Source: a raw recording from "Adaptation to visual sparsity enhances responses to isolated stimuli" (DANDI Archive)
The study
The authors use two-photon microscopy to image genetically targeted neurons of the motion-vision pathways in living, head-fixed Drosophila viewing light and dark patterns. They ask how ON-pathway (brightening) and OFF-pathway (darkening) neurons adapt to stimulus sparsity, that is, whether contrast changes are rare and isolated or dense.

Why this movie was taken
It is one of many recordings across cell types and flies, not chosen for what it shows, and may be uneventful. Tm2 neurons (OFF-pathway medulla cells) express GCaMP6f (brighter = more calcium) in a female aged 2-7 days (R28D05AD/R82F12DBD split driver); one optical plane of the optic lobe. Top: fluorescence. Bottom: change from each pixel's clip median (grey none, white brighter, black dimmer). This is the first minute of 15 min: 195 frames, 0 to 59.69 s, about 0.31 s apart, each averaging 4 raw frames at a stated 13 frames/s (the file also carries a conflicting rate of 3). Stimulus identity and times, and the scale, are not recorded. Images are smoothed and background-subtracted; bleaching is uncorrected. Speckle is photon noise; paired black and white edges may be tissue motion, whole-image jumps are not neural activity, and faint stripes may be stray stimulus light.

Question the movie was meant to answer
Does Tm2 calcium fluorescence change during this minute of the visual experiment, and if so where, when and in which direction?

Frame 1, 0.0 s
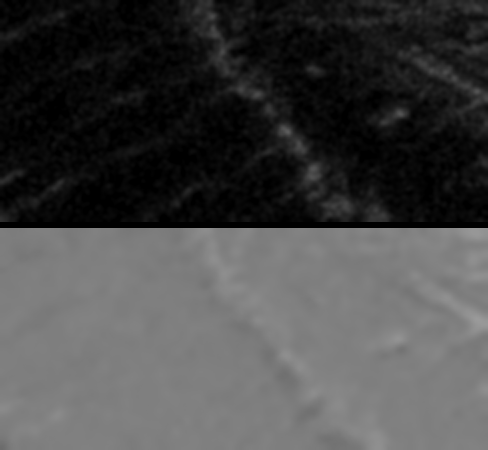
Tm2 neurons carry the darkening half of the fly's motion vision. From other work, one Tm2 cell serves each medulla column. It receives input largely from lamina neuron L2, which responds to light decrements, and sends an axon through the medulla to the lobula. There it contacts dendrites of T5, the first direction-selective OFF cells. Tm2 is thought to signal with graded voltage rather than spikes. Darkening depolarizes it and lets calcium into its processes, where GCaMP6f brightens with a lag of tenths of a second. The experiment asks whether this response is rescaled when contrast changes are rare rather than dense.

In this plane, Tm2 processes line up across columns as a beaded oblique band, probably a layer of synaptic arbors or terminals. Thin fibres running toward it on one side are probably axons, while denser processes lie on the far side. Which neuropil layer this is cannot be settled from the frame.

GCaMP6f is dim throughout, which suggests modest calcium, though expression and focus also set brightness. Change from the median is slight; the paired pale and dark edges along the band fit a small tissue displacement, so no Tm2 response can be claimed yet.

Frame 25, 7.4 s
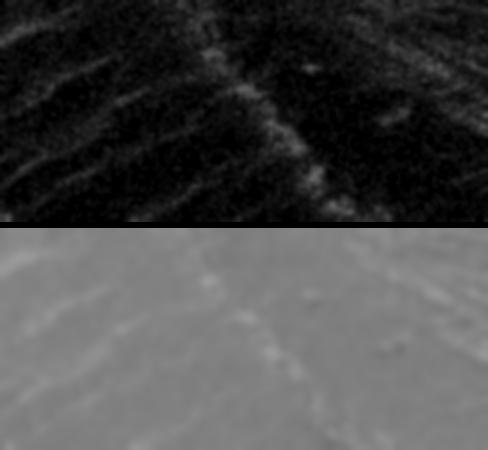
The Tm2 arbors go through two calcium rises before settling. The first is brief: at 0.3 s GCaMP6f at one end of the band more than triples, and most of that gain is gone by 0.9 s. The second builds along the whole band from about 2 s, peaks between 3.4 and 4.6 s, strongest at that same end at first, and has largely faded by 6.2 s.

At 4.3 s the arbors in all columns, and several fibres, lose about half or more of their excess within one frame and largely regain it by 4.6 s, while the far-side and isolated processes hold. A dip so simultaneous suggests shared input. Another fly's Tm2 cells, filmed over the same first minute, show the same slow rise and the same dip, and Tm3 cells of the ON pathway in a third brighten sharply at that moment. A common stimulus with a brief brightening would explain all three; Tm2 terminals have an ON receptive field as well as an OFF one (PMC8371135).

The focal plane also drifts, since the isolated processes become clearer and stay so, but drift cannot produce the dip and rebound. By 7.1–7.4 s the outermost fibre has brightened while the band is only slightly above its median.

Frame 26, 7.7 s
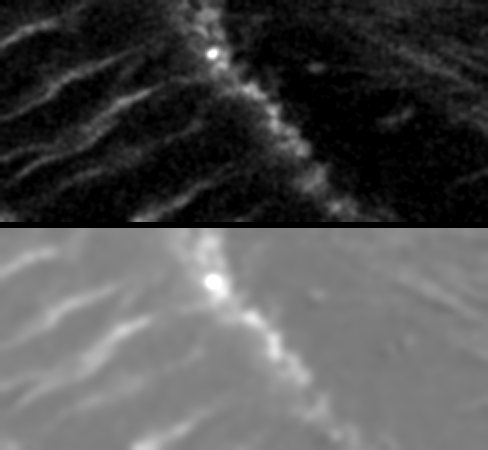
The Tm2 cells probably let in calcium abruptly across many columns. Within one frame, GCaMP6f brightens along most of the band and along several thin fibres leading to it, most strongly toward one end, where a single spot far outshines its neighbours. That spot may be one column's arbor or terminal responding strongly. The fibres brighten along much of their length, as expected if graded depolarization opens calcium channels in both axon and arbors. A rise within about 0.3 s suits a fast OFF response to darkening over many columns, unlike the slower, staggered earlier event, but the stimulus is unknown.

The isolated processes beyond the band hardly brighten and the far-side processes dim, so a laser-power change or uniform stray light is unlikely. Focus is harder to exclude: structures shift slightly, the fibres look sharper, and the far side loses signal as the band gains it. Tissue movement could therefore supply part of the rise, including the bright spot. A smooth decay in the same place would favour calcium.

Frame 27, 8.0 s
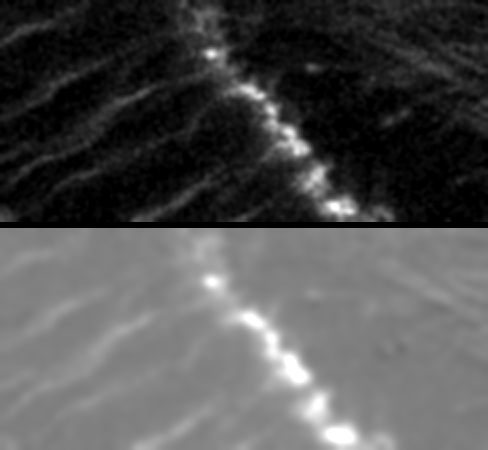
The Tm2 calcium rise is now strongest in other columns. The arbors along the middle and far end of the band, only modestly bright at 7.7 s, gain GCaMP6f signal sharply, while the spot that led the response dims in place and its neighbours at that end fade. The last note's one-frame rise was therefore only the start for most columns.

Because Tm2 columns are retinotopic, this order would fit darkening that reaches neighbouring points in turn, such as a moving dark edge, but a patchy stimulus or different response delays could also produce it.

Several axon-like fibres dim, especially those on the side of the early end, while the arbors brighten. Calcium may clear faster from thin axons than from arbors, or those columns may already be recovering.

The isolated processes beyond the band stay nearly steady, and the beads barely shift. Opposite changes along one band make a uniform light artefact unlikely and calcium the better reading, though a tilt in focus could still contribute.

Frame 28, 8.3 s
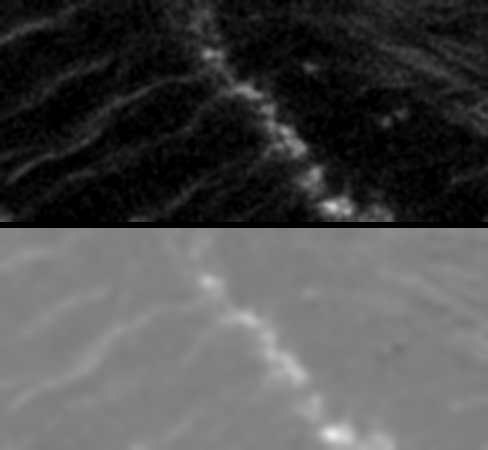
The Tm2 columns are now recovering together, so calcium entry has probably fallen sharply across most of the band. GCaMP6f dims in nearly every arbor but stays above its median. The beads largely keep their places and shapes, which supports the calcium reading over focus.

Losing much of the excess within one frame is close to the fastest fall GCaMP6f usually allows, suggesting that the depolarizing drive ended quickly while pumps and buffers cleared calcium. The whole event is far briefer than the earlier seconds-long one.

Recovery is uneven: the cluster toward the far end remains brightest, and the outermost arbors beyond it hold or slightly gain signal. That extends the order seen at 8.0 s and would suit darkening reaching those columns last, though slower clearance there would look similar.

Several axon-like fibres also fade, but one long fibre stays clear right up to the band. A slight shift and the changed shape of an isolated process show that some tissue movement continues.

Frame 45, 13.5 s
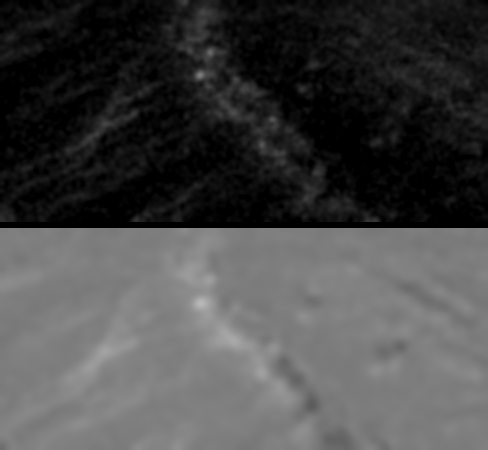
The Tm2 columns completed their recovery, and calcium then rose again across the near and middle columns. By 9.2 s GCaMP6f is close to its median in nearly every arbor, including the far-end cluster that had been brightest. The beads kept their places as they dimmed, which strengthens the calcium reading of the 7.7–8.3 s event and fits pumps and buffers clearing a brief influx.

The arbors stay near that level until about 12 s. At 12.6 s the far-end arbors gain a little signal, the arbors past the middle peak near 12.9 s, and the near columns and the long axon-like fibre keep brightening to 13.2 s, as the far end falls back. This would suit a weak activation travelling from the far end toward the near end, opposite to the order at 8 s, though the far-end gain is slight.

At 13.5 s the whole field appears twice, as two displaced copies in nearly equal parts, so the jump took place between raw frames. Image alignment or an abrupt brain shift could cause it, and it does not show that the fly moved. The dim far end is therefore no evidence of altered calcium, while the bright spot is the active near arbor seen in its displaced position.

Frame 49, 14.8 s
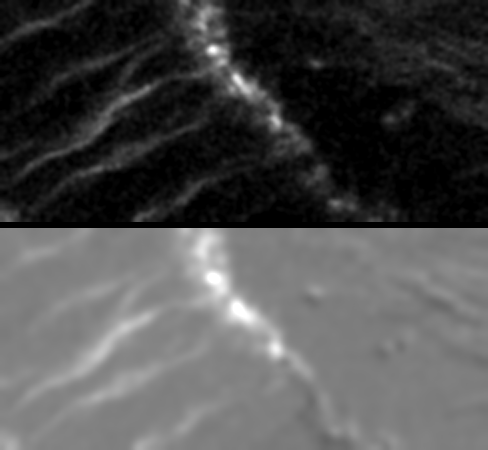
The Tm2 arbors keep taking up calcium in the near and middle columns while the picture jumps and returns. Followed through the displacement, GCaMP6f in these arbors climbs at each sharp frame: their excess at 13.2 s has more than doubled by 14.2 s and nearly quadrupled by 14.8 s, after the beads are back in place. The rise is present at both positions, so displacement did not create it. The doubled beads at 14.5 s are two positions caught in one averaged frame, and their dimness there is not a loss of calcium.

The displaced copy stays rigid beside a blank strip from 13.8 to 14.2 s and enters and leaves between raw frames. That suits an image-alignment step, or an abrupt brain shift restored with it, and cannot be read as behaviour.

The axon-like fibres brighten along their length, while the isolated processes hardly gain. The far end stays near its median, so the active columns end at a fairly sharp boundary past the middle.

Another Tm2 fly filmed over the same minute has only a brief pulse at about this time, so the shared stimulus alone probably does not explain a rise that keeps growing. Local darkening on the eye, behavioural modulation or a changed focal depth remain possible.

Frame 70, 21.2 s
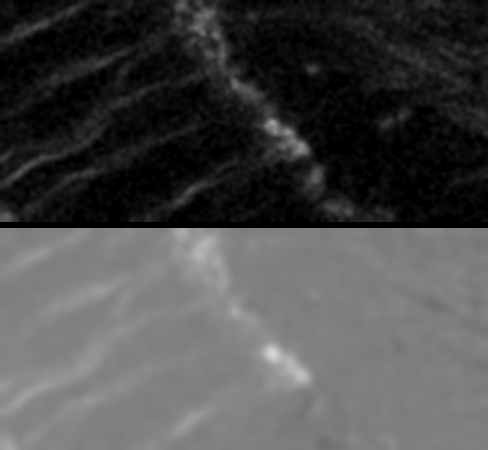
The Tm2 columns sustain their calcium rise for about two more seconds, then recover slowly, while activity moves to columns past the middle. GCaMP6f changes little in the near and middle columns as a whole until about 16 s, then falls. The outermost near arbors hold longest, until about 18 s, and keep more of their excess than their neighbours toward the middle. Meanwhile one arbor past the middle stays high to 20 s, and the two clusters just beyond it roughly double, peaking at 19.7–20.0 s. At 21.2 s these clusters are among the brightest, and the far end has stayed at its median throughout.

This decline takes several seconds, against a fraction of a second at 8.3 s. Clearance and sensor decay alone should be faster, so the drive probably weakened gradually and its boundary crept across neighbouring columns. In another Tm2 fly the same seconds hold only a brief pulse near 19.7 s, when this fly's middle columns gain a small bump. That pulse may be a shared stimulus added to a sustained drive peculiar to this fly.

The long axon-like fibre fades with the near columns, while a fibre heading toward the active clusters stays clear, perhaps because it serves those cells. The beads drift slightly, so focus could shape part of the decline.

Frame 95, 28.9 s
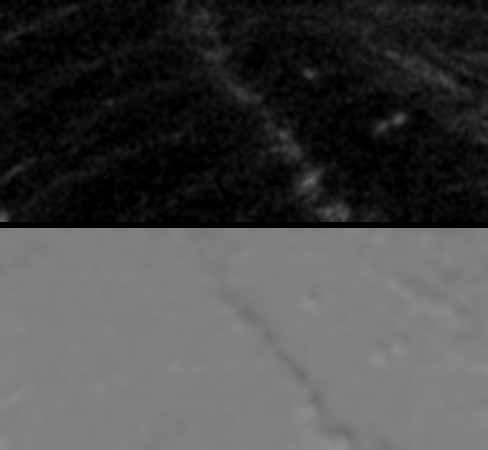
The Tm2 columns finish recovering, with brief calcium pulses on top of the decline. At 22.5 s the clusters past the middle do not merely hold: GCaMP6f there rises by about half within one frame, the far end gains slightly as well, and the gain is gone by 22.8 s. Near and middle arbors hardly change. Most of the remaining excess then goes by 24.3 s.

A weaker activation follows. The outermost far-end cluster roughly doubles at 24.6 s and drops at 24.9 s, when the clusters past the middle gain a little, and the outermost axon-like fibre at the near end flickers brighter at 25.2 s. That order, from the far end to the near end, would suit a stimulus crossing the retinotopic columns, with most columns hardly answering after their long activation. Another Tm2 fly filmed over the same minute also has a pulse close to 25.5 s, which supports a shared stimulus.

By 26.5 s nearly every arbor is at its median, and the axon-like fibres are barely visible by 28.9 s, as expected if calcium falls throughout these cells. The isolated processes stay steady as the band dims, which favours a real calcium fall. The dark line along one side of the band fits a slight displacement of the arbors better than calcium below baseline.

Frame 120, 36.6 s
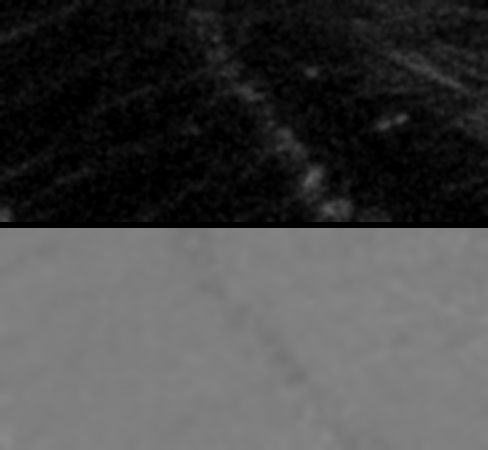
Calcium enters strongly in only a few Tm2 columns, at the far end of the band, but the activation probably starts at the other end. At 31.7 s the outermost axon-like fibre beside the near end brightens for a frame; at 32.0 s a side branch by the near-end arbors flickers as the second-to-last far cluster rises; at 32.3 s the outermost far cluster peaks at about four times its resting signal above rest and saturates the display. It has lost three quarters of that gain by 32.6 s and is back at rest by 33.2 s. Influx and clearance together take little more than a second.

The near and middle arbors gain only a fifth to a third of their resting signal, against three- to fourfold gains at 7.7–8.3 s, and the isolated processes do not brighten, so a global light change is unlikely. The weak columns are the ones that carried the prolonged rise, while the far end, which did not, answers as strongly as it did at 8 s. Columns that were active for seconds may be depressed or adapted; a stimulus reaching only part of their visual field, or a shift of focus, would also fit.

By 36.6 s the band is quiet. Its faint, patchy deficit may partly reflect resting calcium below a median raised by earlier activity.

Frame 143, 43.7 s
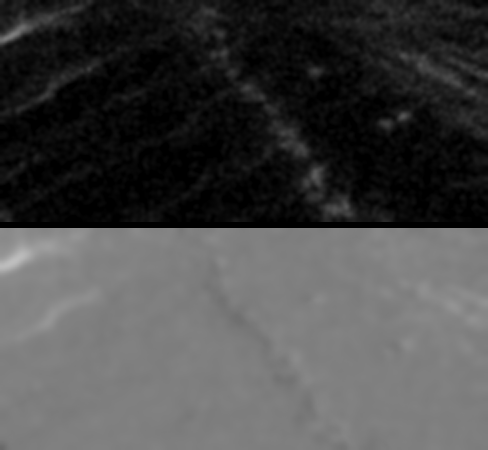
A brief wave of Tm2 calcium crosses the band at 36.9–37.5 s. GCaMP6f first brightens in the two far-end clusters at 36.9 s, while the near and middle arbors stay at rest. At 37.2 s those clusters are fading, and the middle and near arbors and a side branch beside the near end rise. At 37.5 s the arbors are almost back, and the outermost axon-like fibre on that side brightens in its turn. The order is the reverse of that at 31.7–32.3 s. Neighbouring columns activated in sequence would suit a dark edge crossing the retinotopic array, and other flies filmed over the same minute respond close to this time, though the stimulus is unrecorded. The near and middle columns, nearly silent at 32 s, now gain up to about their resting signal, so they may be recovering responsiveness after the prolonged episode.

From 37.8 to 43.4 s the cells rest. At 43.7 s the outermost fibre brightens about fourfold and its neighbour similarly, while the arbors stay near rest, as that fibre did more weakly at 31.7 s. Its lead suggests that the next activation is entering from the near end. Focus is a rival explanation, because the far-side processes sharpen and the band shows a thin edge deficit; a decay in place would favour calcium.

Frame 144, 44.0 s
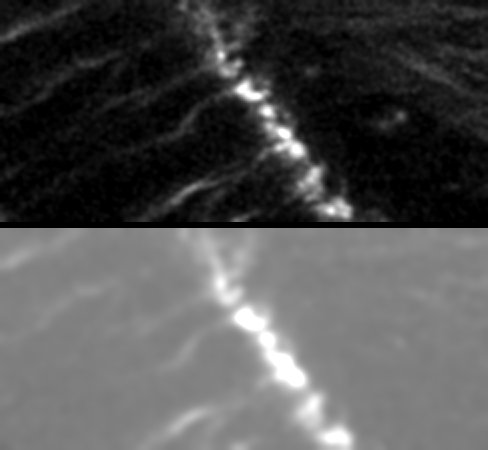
The Tm2 cells probably open calcium channels almost together across the array, as a strong OFF response to widespread darkening would make them do. Within one frame, GCaMP6f brightens in nearly every arbor along the band, most intensely through the middle columns and least at the end nearest the two fibres active at 43.7 s. Two other axon-like fibres brighten as well, and one can be followed into a bright bead, which supports axon and arbor belonging to the same cell.

The beads stay in place, and the isolated and far-side processes hold or dim slightly, so neither displacement nor a global light change easily explains so large a gain, though focus could add to it.

The two early fibres fade largely in place, which favours the calcium reading of 43.7 s. Their lead of about 0.3 s could mean that darkening reached their columns first and then spread, as in the staggered event at 7.7–8.3 s, but the stimulus is unknown.

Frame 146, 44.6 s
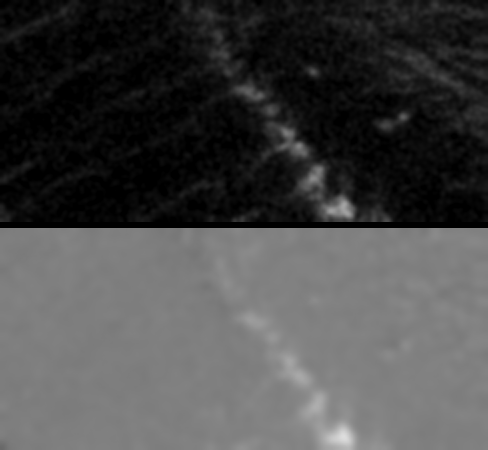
The Tm2 columns relay a calcium pulse along the band, then clear it quickly. At 44.3 s GCaMP6f is already fading at the end nearest the two fibres that led, while the middle arbors stay bright. The opposite end, which also responded at 32.3 s, reaches its peak, with a fine branch and a cluster beyond it brightening too. By 44.6 s every arbor has dimmed, but that last end keeps the most excess. The 44.0 s note therefore overstated simultaneity: from the first fibres to the last arbors takes about 0.6 s.

Neighbouring columns responding in order would suit a dark edge sweeping across the retinotopic array, each cell depolarizing briefly, though the stimulus is unknown.

The axon-like fibres are almost at rest ahead of the arbors, but they do not clear calcium faster. The fibre that meets a bright middle bead starts to fall one frame before that bead, and once falling both lose about four fifths of their excess per frame. The fibre's drive probably ended sooner, either because its own column was reached earlier or because activation leads in the axon. The fall is close to GCaMP6f's fastest. The beads keep their places, although a small focus shift may contribute.

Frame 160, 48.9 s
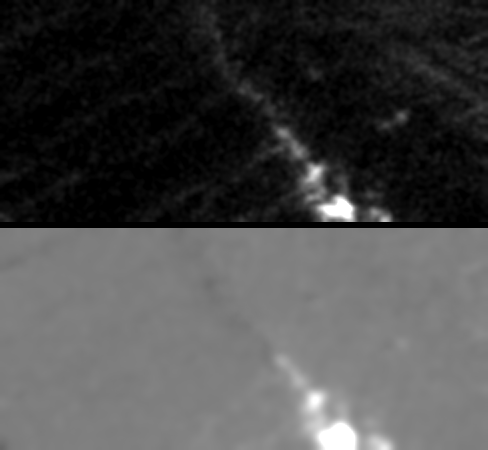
The Tm2 columns complete their recovery, rest for about three seconds, then probably take up calcium strongly at one end of the array. GCaMP6f is close to its median in nearly every arbor by 45.2 s, which confirms the rapid clearance. Apart from small displacements, the band stays quiet through 48.3 s.

By 48.9 s the end that responded last at 44.3–44.6 s, and locally at 32.6 s, brightens intensely. Its outermost cluster saturates the display, the cluster beyond it joins in, and the excess tapers toward the middle columns. The opposite end stays at or slightly below its median.

Such a graded pattern would suit darkening centred on these columns, or an edge just entering from this side, opposite to the order at 44 s. A rise in the middle as this end fades would favour the edge.

The beads shift slightly, but the isolated processes hardly brighten, so neither movement nor a global light change easily explains so large a gain. The axon-like fibres barely respond, perhaps because the active cells' axons lie outside this plane.

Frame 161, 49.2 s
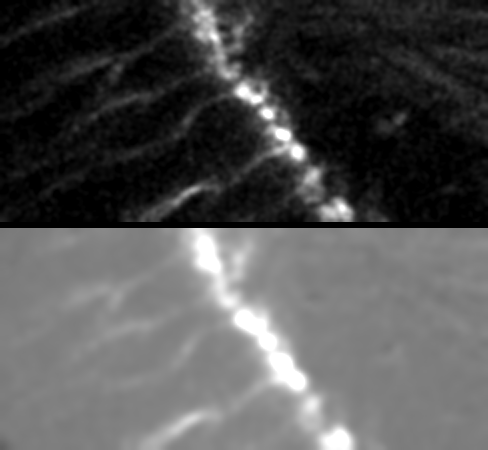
The Tm2 activity spreads from the end that led at 48.9 s to the rest of the array, as calcium channels probably open in the remaining columns. Within one frame, GCaMP6f brightens intensely in the middle arbors and strongly at the opposite end, including a side branch there. The leading cluster falls from its peak, and the cluster beyond it fades almost away. This is the pattern the last note said would favour an edge over stationary darkening, and it runs opposite to the sweep at 44 s. In other work, single Tm2 cells are not direction selective, so edges moving either way should excite them. Delayed full-field responses remain possible, and one frame cannot order the middle and opposite end.

Several axon-like fibres brighten too; the strongest joins a bright middle bead, supporting shared calcium entry along one cell. The beads keep their places while the isolated processes hold or dim slightly, so neither a global light change nor simple displacement explains the gain, though a focus shift could add to it.

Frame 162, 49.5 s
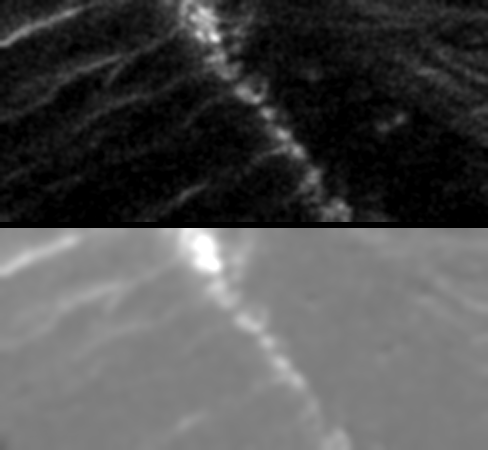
The wave of Tm2 calcium reaches the last end of the array while the columns behind it recover, completing the order that 49.2 s left open. GCaMP6f falls sharply in the middle arbors and at the end that led at 48.9 s, yet the outermost arbors at the opposite end hold or gain signal. The side branch there already fades. The strong middle fibre and its bead dim together, consistent with calcium clearing throughout one cell.

Beyond the last end, the outermost axon-like fibre brightens sharply. It lies on the side of the fibres that led at 43.7 s, so the two events run in opposite orders, each taking roughly 0.6 s. This strengthens the case for edges crossing the retinotopic array both ways, although stimulus timing is unknown.

The middle beads keep their places as they dim, favouring calcium clearance. Some far-side processes become clearer, so a focus shift may contribute to the fibre's gain.

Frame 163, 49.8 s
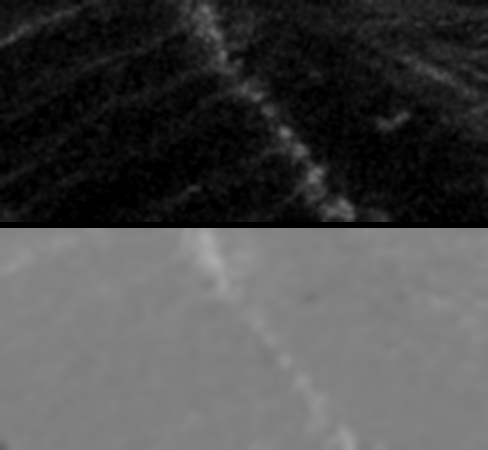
The Tm2 columns are now clearing calcium across the whole array, including the end the wave reached last. GCaMP6f there falls from saturating the display to a modest excess within one frame, and the middle arbors, already fading, drop close to their medians. The depolarizing drive has therefore probably ended everywhere, leaving pumps and buffers to finish the job. With no column gaining signal behind it, the event looks like a single brief pass lasting about a second, as at 44 s.

The outermost axon-like fibre loses most of its brightness while staying faintly visible in place, which favours the calcium reading of its rise at 49.5 s.

The fall is near GCaMP6f's fastest, and focus may exaggerate it: the beads shift slightly, a short fibre appears beside the lower arbors, and the isolated and far-side processes become clearer. The slight excess remaining at the leading end may partly reflect this displacement.

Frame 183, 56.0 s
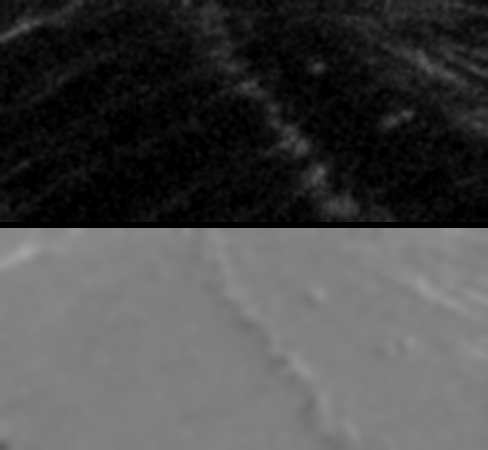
The Tm2 columns finish clearing calcium by 50.8 s, when GCaMP6f is near its median in every arbor, including the end the last wave reached. The beads largely keep their places as this excess disappears, supporting a calcium decay. Whatever drove the wave left no prolonged response, unlike the episode around 14–25 s.

The array is not wholly silent afterward. At 51.7 s a few arbors past the middle gain about half their resting signal for a single frame, and the fibre leading toward them doubles with them, while the ends stay at rest. A small, local calcium influx in one or two columns is the likely reading, outside the order of the waves. Then the band is quiet again through 55.4 s.

At 55.7 s the outermost axon-like fibre at the near end brightens sharply, with its neighbour, and at 56.0 s both are still raised but fading; the arbors have not followed. As at 43.7 s, this could be calcium entering first in columns on that side. The far-side processes also sharpen and the band shows paired gain and loss along its length at 56.0 s, so a slight displacement or focus change contributes. Brightening of the nearby arbors next would favour calcium.

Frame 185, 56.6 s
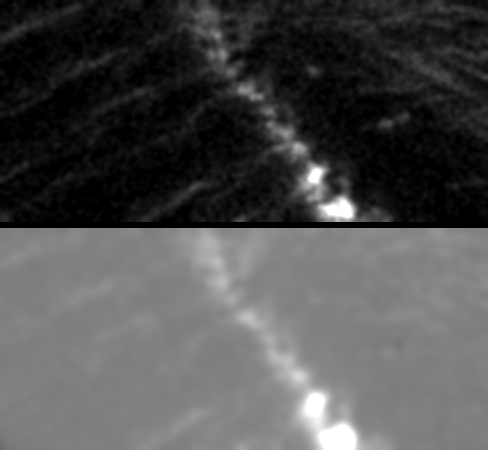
Another wave of Tm2 calcium crosses the array, starting at the end where the outermost fibre first gained signal at 55.7 s. By 56.3 s that fibre, its neighbours and the arbors nearest them have brightened together, the outcome the last note said would favour calcium over focus. By 56.6 s those fibres and first arbors are fading, GCaMP6f has risen through the middle, and the two clusters at the opposite end go from near their medians to saturating the display.

The order repeats that at 43.7–44.6 s and reverses that at 48.9–49.5 s, as edges darkening the retinotopic columns from alternate sides would produce, though the stimulus is unknown. The outermost fibre also led at 31.7 s, so its three leads come 12 s apart, with the opposite order between them at 36.9 and 48.9 s. So regular an alternation points to an external stimulus. The middle responds more weakly than in either of the last two waves, perhaps from focus or a patchier drive. One fibre nearer the late end already brightened at 56.3 s, so the order is not perfectly sequential.

The beads barely shift between these last two frames and the isolated processes change little, so neither movement nor stray light readily explains the wave.

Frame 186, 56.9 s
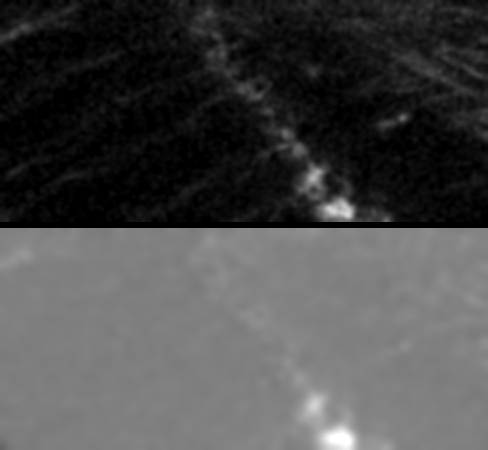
The Tm2 columns are now clearing calcium across the array, so the wave probably ends at the far end, with no column behind it taking up the response. GCaMP6f falls close to its median in the first and middle arbors. The two clusters that saturated the display at 56.6 s also dim in place, but the outermost keeps the most excess. Its drive may have ended last, though a higher peak, hidden by that saturation, would also leave more calcium to remove. From first fibre to this decline takes about a second, as in the waves near 44 and 49 s.

Most axon-like fibres have faded almost to rest, including the one that brightened out of order at 56.3 s. A stretch of the outermost fibre on the early side gains signal instead. Because the isolated and far-side processes also sharpen slightly, a focus shift explains this at least as well as new calcium entry, and may exaggerate the arbors' fall.

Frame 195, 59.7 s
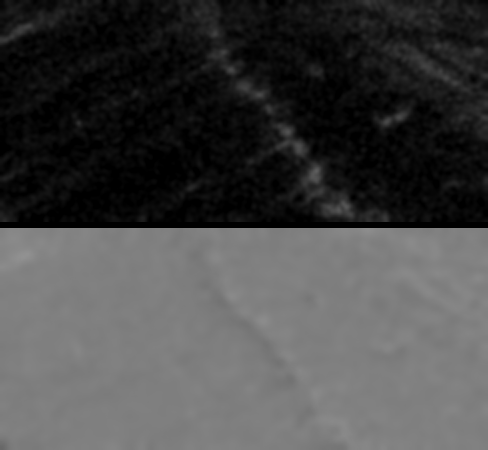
The Tm2 columns finish clearing calcium and return to rest. The two far-end clusters lose most of their excess by 57.2 s, the outermost again last, and no arbor is clearly above its median by 57.8 s. The last column to respond therefore recovers about as fast as in the earlier waves, with no sign of prolonged drive.

The outermost axon-like fibre on the early side brightens further at 57.2 s and fades by 57.8 s without the arbors following. Calcium in a cell whose arbor lies outside this plane could explain that, but the fibre gains signal again at 58.2–58.5 and 59.4 s, when the far-side processes or the shape of an isolated process change too, so focus probably contributes.

From about 58 s the tissue mainly shifts slightly, and the small deficit along one side of the band is not evidence of lower calcium.

Over this minute, Tm2 calcium mostly rises briefly and returns to rest, apart from the prolonged episode at 13–25 s. The brief waves alternate in order, about 5 to 7 s apart in the second half, and two other flies filmed over the same minute respond close to the same times. That makes a shared visual stimulus crossing the columns in alternate directions the likely cause, although its identity is not recorded.

